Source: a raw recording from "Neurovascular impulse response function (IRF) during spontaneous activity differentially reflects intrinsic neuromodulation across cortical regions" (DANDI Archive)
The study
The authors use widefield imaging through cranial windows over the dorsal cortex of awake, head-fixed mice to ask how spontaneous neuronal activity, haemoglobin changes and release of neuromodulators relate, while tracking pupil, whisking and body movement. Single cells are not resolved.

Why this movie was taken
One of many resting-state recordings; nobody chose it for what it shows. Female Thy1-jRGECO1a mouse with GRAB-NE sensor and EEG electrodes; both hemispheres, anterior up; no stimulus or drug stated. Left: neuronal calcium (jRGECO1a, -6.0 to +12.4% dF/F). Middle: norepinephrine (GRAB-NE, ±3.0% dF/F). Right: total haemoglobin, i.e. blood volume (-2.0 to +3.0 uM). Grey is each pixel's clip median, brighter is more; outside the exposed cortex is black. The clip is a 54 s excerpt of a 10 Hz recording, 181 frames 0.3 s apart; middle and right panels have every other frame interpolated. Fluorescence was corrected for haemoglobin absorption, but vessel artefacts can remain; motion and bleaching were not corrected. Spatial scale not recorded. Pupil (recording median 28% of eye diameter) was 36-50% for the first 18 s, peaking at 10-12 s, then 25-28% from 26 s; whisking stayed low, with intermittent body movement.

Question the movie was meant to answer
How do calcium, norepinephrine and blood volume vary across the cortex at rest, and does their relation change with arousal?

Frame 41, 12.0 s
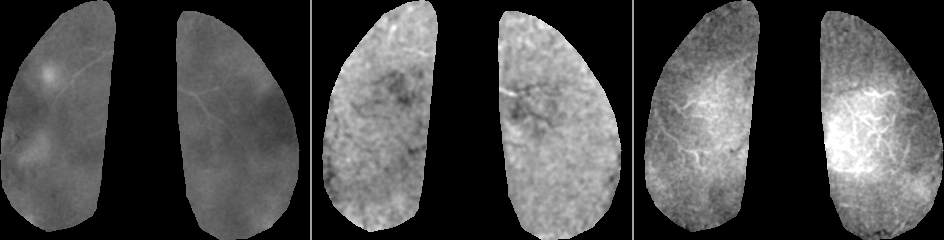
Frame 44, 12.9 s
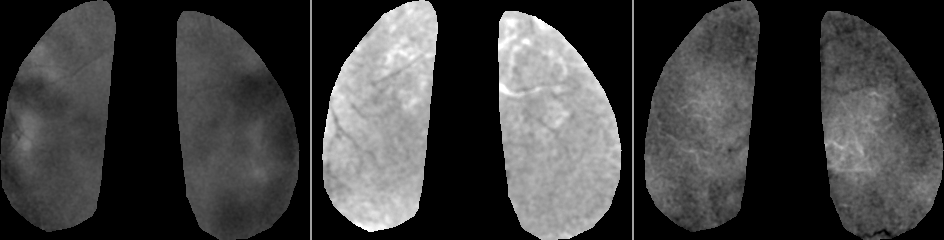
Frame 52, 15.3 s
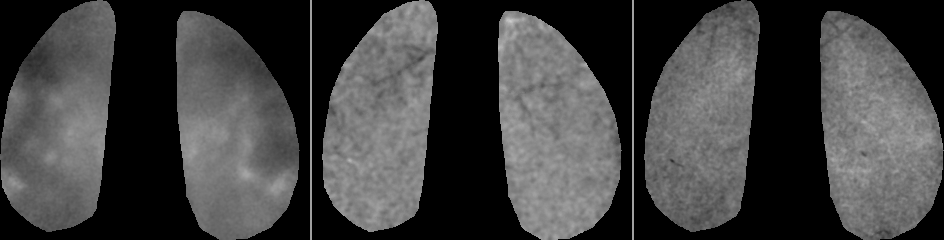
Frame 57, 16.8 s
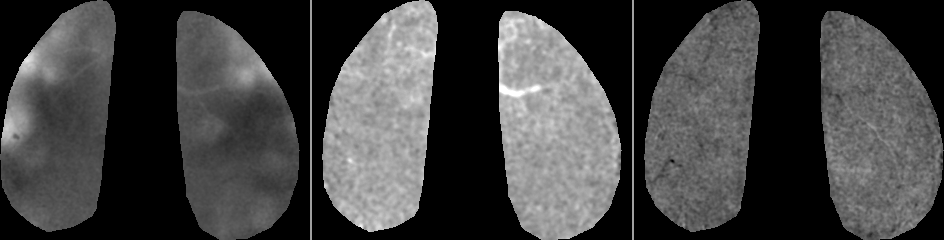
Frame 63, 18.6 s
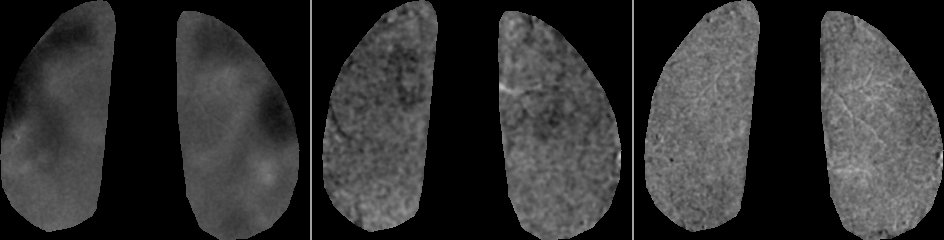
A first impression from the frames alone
One compact left anterolateral focus re-ignites at nearly the same spot throughout the clip. Seen: a small, sharply bounded calcium focus appears at almost the same place in the fixed close-up at 12.0, 16.8, 18.3, 27.6, 32.4, 39.0 and 49.2 s. Sometimes it has a tail running backward (18.3, 27.6 s). At 16.8 and 39.0 s it sits inside a wider paired anterolateral burst. At 12.0, 18.3, 27.6 and 32.4 s it stands nearly alone with a weak or absent right partner, and at 32.4 s it is an active island beside a deep lull. The notes treat these as unrelated 'left foci'. Inference: a fixed local circuit may be unusually excitable, for example a motor hub for forelimb, jaw or whisker that leads or outlasts paired bursts. A less benign option is an irritative focus near an EEG electrode, or interictal-like events. It occurs in both pupil states, so arousal alone does not set it.

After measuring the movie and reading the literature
Recurring cortical hotspot is probably an ordinary paired area
A small patch of left front-side cortex really does flare up again and again at one spot, but a weaker partner flares on the right and a similar spot appears in two other mice without EEG electrodes, so it is more likely a normal cortical area than an irritated focus.

A small calcium island igniting repeatedly at one place could be a pathological focus or simply a cortical map in use. The tests that would separate these best, EEG alignment and 10 Hz timing, could not be run. Others could.

The observation is right. Seven of seven listed frames peak on one left anterolateral spot. Blind detection finds 31 peaks there with 1-2 pixel scatter and 2.5 times the density limit from randomised peaks. The norepinephrine and blood-volume panels show no matching hotspot in this movie. Median subtraction cannot create it, and the fluctuation persists without spatial filtering.

The interpretation of a special focus is not supported. A partner lies near the reflected position. Eight of eleven right events coincide with a left one, above chance, and coupling peaks at zero lag. The partner is weaker, and its density fails at a stricter threshold, so the reader's "equally frequent mirror focus" criterion is only partly met.

Four of four other calcium movies have a strong focus near the corresponding place. The match is within 1-6 pixels in two further runs of this mouse and 3 pixels in Thy1_301, where it passes the density test. It is looser in Thy1_288, 9-12 pixels off, where the left side fails two of three density tests. Neither of those two mice is listed with EEG electrodes, which argues against an electrode cause. Two mice support the site firmly, and a third less so.

Several measurements go the other way. Left fluctuates more than right in three of three runs of this mouse, and ten of eighteen left events stand alone by fixed threshold. Scaling each side gives eight left-alone against four right-alone here, but nine against ten and five against six in the other runs. Focal peaks do not follow body movement in this movie, although mean calcium does. Homotopic coupling is common across cortex, so it shows ordinariness rather than identity.

The best reading, about 80%, is a normal bilaterally represented sensorimotor area. Its body part, perhaps mouth or forelimb, is inferred from position alone, and its cause is untested. Epileptiform GCaMP6 lines show a separate cluster of large brief events; nothing like that is evident here, but small interictal events cannot be excluded.

The nearest opened paper, PMC10592480, already divides resting activity in the same line into bilaterally symmetric regions including mouth and forepaw. Only the left bias of one mouse is left, and unequal optics could explain it. The source paper was not found.

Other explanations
1) Irritative or interictal focus near an electrode (about 4%). Against: right partner; a similar site in two mice without stated electrodes; kurtosis at the 77th percentile (92nd in other6); irregular graded events, unlike the separate cluster of large brief events in PMC5604087. For: the persistent left bias. EEG was not available, electrode positions are unknown and 0.3 s sampling can miss spikes, so not excluded. 2) Normal area with an unusually excitable or stronger left member that leads or outlasts paired bursts (about 11%). For: left bias in 3 of 3 runs; left activity again at frames 92-94 after the pair at 89-90; the left a frame ahead at 79-80. Against: mean lag zero; z-scoring gives 8 v 4 alone in main, 9 v 10 in other5, 5 v 6 in other6, so independence is not consistently left-sided; unequal optical access or expression was not tested. 3) Vessel, motion, window-edge or processing artefact (about 3%): no matching hotspot in GRAB or HbT in main, though at the other5 right site GRAB and HbT variance are at the 95th percentile, and other2 right HbT at the 92nd, so vascular contribution there is possible. 4) Chance recurrence (about 2%): rejected by density in 3 of 3 runs of this mouse.
Projection or excerpting: subtracting a constant clip median cannot create events at one place in time, and the focus's variability survives without DoG filtering. It does set event amplitudes relative to each clip, the display clips extremes, and 54 s excerpts cannot give true rates. DoG sharpening sets the apparent 16 px width. Widefield sums over depth and scattered light, so a true source size is unknown.

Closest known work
Nearest: PMC10592480 (opened, passages). Same: Thy1-jRGECO1a line, awake resting mice, spontaneous activity parcellated into 92 bilaterally symmetric regions including whisker, forepaw and mouth, consistent across animals, with strong resting fluctuations in anterior lateral frontal cortex that tend to be symmetric. Differs: clustering and correlation, not events at one site; no left-stronger member in the passages read. Whether its regions include this exact spot was not checked, as figures were unavailable. What is left as new: only one mouse's left-over-right amplitude bias. PMC10174627 (opened, passages): spontaneous calcium domains, some with a smaller mirrored partner, similar across recordings of an animal; GCaMP, transcranial. PMC5328594 (opened, passages): spontaneous activity mapped to sensorimotor networks, unilateral and bilateral. PMC5604087 (opened, passages): interictal-like events in some GCaMP6 lines, larger and in a separate cluster. PMC11177117 and PMC6181368: abstracts only.

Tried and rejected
Not runnable: EEG alignment, 10 Hz full-recording analysis, raw reflectance, atlas registration. Came out against or null: focal peaks versus 2 s movement bins in main (rho -0.05); right-site density at threshold 1.5 in main; left-site density in other2 at 1.2 and 1.5; precise position match in other2; homotopy as a distinguishing feature (66th-89th percentile of seeds). Delayed HbT correlation is weak (left 0.21 at 1.8 s; right 0.38 at 0.9 s); HbT is interpolated and lags were scanned, so no weight. Checks failed on code errors and were rerun. My earlier statement that the mirror is always the best match was too strong: matches lie near it, 4-13 px away.

